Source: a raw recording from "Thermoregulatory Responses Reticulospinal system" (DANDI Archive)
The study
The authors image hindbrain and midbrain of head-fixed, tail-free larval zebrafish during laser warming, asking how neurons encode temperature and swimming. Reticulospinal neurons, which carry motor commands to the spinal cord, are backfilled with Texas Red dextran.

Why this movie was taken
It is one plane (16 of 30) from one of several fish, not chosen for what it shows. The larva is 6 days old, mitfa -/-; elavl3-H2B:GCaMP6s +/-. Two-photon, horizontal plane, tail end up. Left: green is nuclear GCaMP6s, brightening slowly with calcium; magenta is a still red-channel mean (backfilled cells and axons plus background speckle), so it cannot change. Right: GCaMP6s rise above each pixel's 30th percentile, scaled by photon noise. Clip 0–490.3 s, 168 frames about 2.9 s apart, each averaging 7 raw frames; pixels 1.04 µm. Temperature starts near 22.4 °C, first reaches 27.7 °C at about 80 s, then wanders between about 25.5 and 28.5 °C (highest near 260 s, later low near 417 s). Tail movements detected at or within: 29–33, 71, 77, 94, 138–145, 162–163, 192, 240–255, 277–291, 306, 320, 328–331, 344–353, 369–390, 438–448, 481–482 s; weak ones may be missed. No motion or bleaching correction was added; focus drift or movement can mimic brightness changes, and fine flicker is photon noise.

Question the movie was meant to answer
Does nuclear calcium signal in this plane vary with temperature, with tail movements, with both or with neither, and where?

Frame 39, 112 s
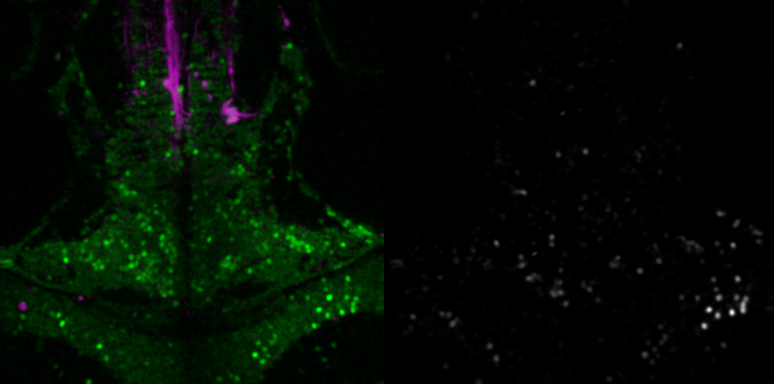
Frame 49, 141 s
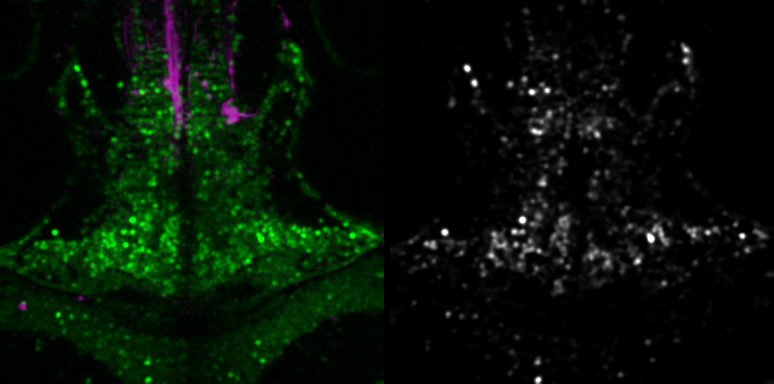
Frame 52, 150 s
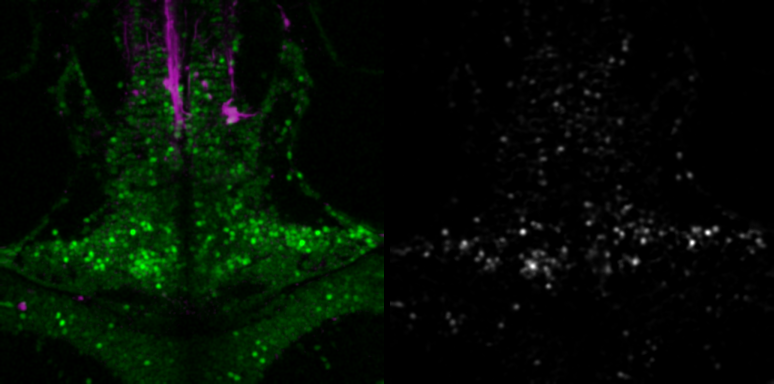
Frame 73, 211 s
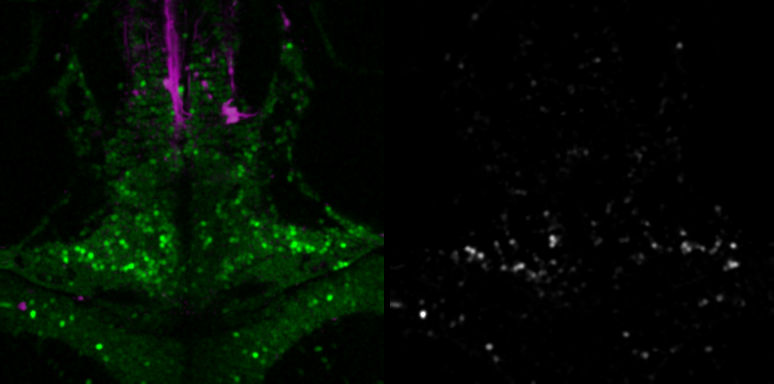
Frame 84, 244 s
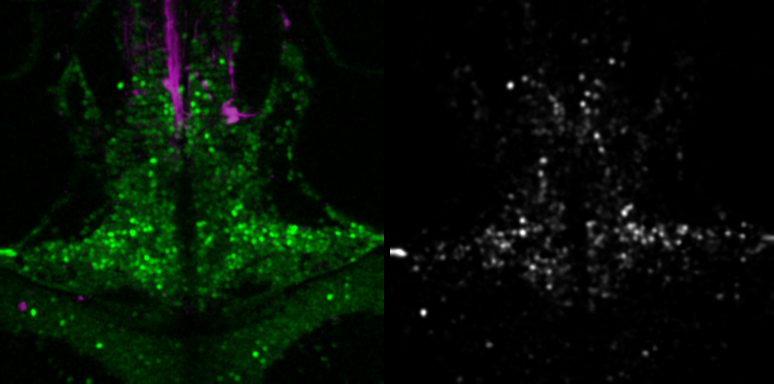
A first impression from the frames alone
A small bilateral midline pair rises in each main warm period and is silent in each cooler gap. Seen: the pair begins to rise at 61-64 s, before the 71 s movement. It is bright at 68-97, 250-264, 364 and 399-405 s, and dim at 112, 208-223, 320-323 and 420-432 s. It ignores the 306 and 320 s movements and outlasts the 390 s swim. Inference: a sparse warm-active hindbrain group beside the reticulospinal output could carry heat drive, or a heat-raised readiness to swim. Its slow fall also fits integration of past temperature. Swimming and axial drift both covary with warmth, so neither is excluded.

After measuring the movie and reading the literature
Paired hindbrain nuclei often brighten with warmth
In one larval zebrafish, three cell nuclei beside the hindbrain midline brightened together in all six warm spells but also once, strongly, while the water was cooling, so the link to warmth is suggestive, its cause is untested, and it was not seen in five other fish.

First, what failed. Tested against the best of 620 nuclei, none of the three is significantly tied to temperature (corrected p 0.32, 1.0, 0.09), and they were chosen from a warm-minus-cool map (5). Swims add nothing reliable beyond temperature (p 0.11; 34). No matching group appeared in 0 of 5 other fish, where planes were not matched (27, 30). Depth movement and causation could not be tested.

What is seen: beside the backfilled reticulospinal bundle in one larval zebrafish, three nuclei (two left, one right) brighten about four- to five-fold (17, 23). Their mean rises in 6 of 6 warm spells, clearly more than neighbouring nuclei in 4 of 6 (34). It begins at 58-67 s, before the 71 s movement, and ignores those at 306 and 320 s (17, 22). 

The claim of silence in each cooler gap fails. Of four sustained gaps, two are silent; in one the group is already rising, and in the last it makes its third-largest peak (2.67 at 399 s, 26.2 °C and cooling), when 12.7% of nuclei across the plane exceed z 3 and no swim is detected (22, 34). It is also silent at 27.0 °C at 135 s, yet active at 26.3 °C at 61 s (17). It is not a thermometer.

Without the correction for selection, the temperature association is better than chance for the mean: untuned temperature adds 0.108 to R2 beyond swims, shift and image similarity (p 0.015), carried by 2 of 3 nuclei (34). Other fishes' temperatures add almost nothing (27). Jumps follow 8 of 16 movement groups (34), but swims also follow warming. 

Could processing have made it? The right panel's baseline subtraction did not: the nuclei are visible in the green panel, which I measured (23). Averaging seven frames blurs timing by about 3 s, too little to create a rise ten seconds before the swim. Projection is not involved, as this is a single plane; but unmeasured depth shift, which tracks warmth in-plane (r 0.79; 13), remains possible. It is unlikely as the main cause, since neighbours change much less in most warm spells and an unregistered local maximum gives nearly the same traces (30). Excerpting matters more: one plane, eight minutes, six warm spells.

My reading is a bilateral group associated with warmth, probably with movement or arousal drive (about 45%). Left-right correlation survives regression (0.83, 0.72; 22), suggesting a shared unrecorded input. Cell identity, connections to reticulospinal neurons and any role in swimming are untested. 

The nearest paper opened is the source study, PMC10310322 (19, 24, 28), which already reports neurons driven by temperature, swimming or both, and swim-start neurons in medial hindbrain. What is left is a location and a pairing in one fish.

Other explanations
1. Pure thermosensory level or integrating cells (about 20%). For: rise before the 71 s swim; swim-free frames above 27.5 °C average 1.66, but only 9 frames, from 5 warm spells (22, 34); swims add little. Against: 399 s cooling peak; no consistent threshold; single-temperature fits chose the shortest lag tested (1.5 s), though some multi-term fits chose 15 s, the longest tested (17). Long integration is unsupported, not excluded.
2. Movement, readiness or arousal alone, including undetected tail movements (about 20%). For: 8 of 16 jumps; at 399-408 s 12.7% of nuclei exceed z 3 with no detected swim (22). Against: swims alone CV R2 0.07 (27); no response at 306 and 320 s; rise before 71 s.
3. Axial drift or expansion (about 8%). For: y shift after 60 s correlates 0.79 with temperature (13); drift alone reaches in-sample R2 0.40 (27). Against: its CV R2 is 0.13; shift SD 0.48 px; neighbours change much less in 4 of 6 warm spells; unregistered local maximum tracks the traces at 0.87-0.96 (30). Depth was never measured.
4. Chance selection from 620 nuclei in one recording (about 7%): see corrected p above. The pair's mirror position and synchrony argue against noise, not against a chance match to temperature.

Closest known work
PMC10310322 (opened, excerpts): nearest, and the source study. Same: stimulus, indicator, and neurons driven by temperature, by swimming, or by both. Differs: population classes; no near-midline pair beside a backfilled neuron in the passages read. What is left as new is only a location and left-right pairing, in one plane of one fish. 
PMC12151342 (opened, excerpts): models those mixed-selectivity neurons; no new anatomy in the passages read. 
Haesemeyer 2018 and 2019, cited in PMC10310322 for rate-of-change and temperature-integrating neurons (19), were not found by search and not opened. 
PMC10545542 (not opened, abstract only): reticulospinal locomotor drive, no temperature in the abstract.

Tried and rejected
Drift as main cause: CV R2 0.13 against 0.35 for temperature (27). Temperature x swim interaction: no gain (CV 0.34 to 0.30), or 0.53 to 0.58 only when 385-415 s is dropped (27). Plane-wide excess of temperature nuclei: 3 above r 0.5, null mean 0.8 but max 4, so not exceptional (18). Excess of symmetric pairs: 2 (sharing one left nucleus), null mean 0.12 but max 2 (27). Repeating 165 s stimulus: temperature autocorrelation at 162 s is -0.42 (5). Rising temperature alone: CV R2 0.06-0.23 (17). Uniqueness: nuclei at (208,237) and (233,132) correlate 0.80 and 0.75 with the right member (22). Not run: depth tracking, swim vigour, paralysis, adjacent planes; the files do not contain them. Two last searches were refused for quota (31, 32).

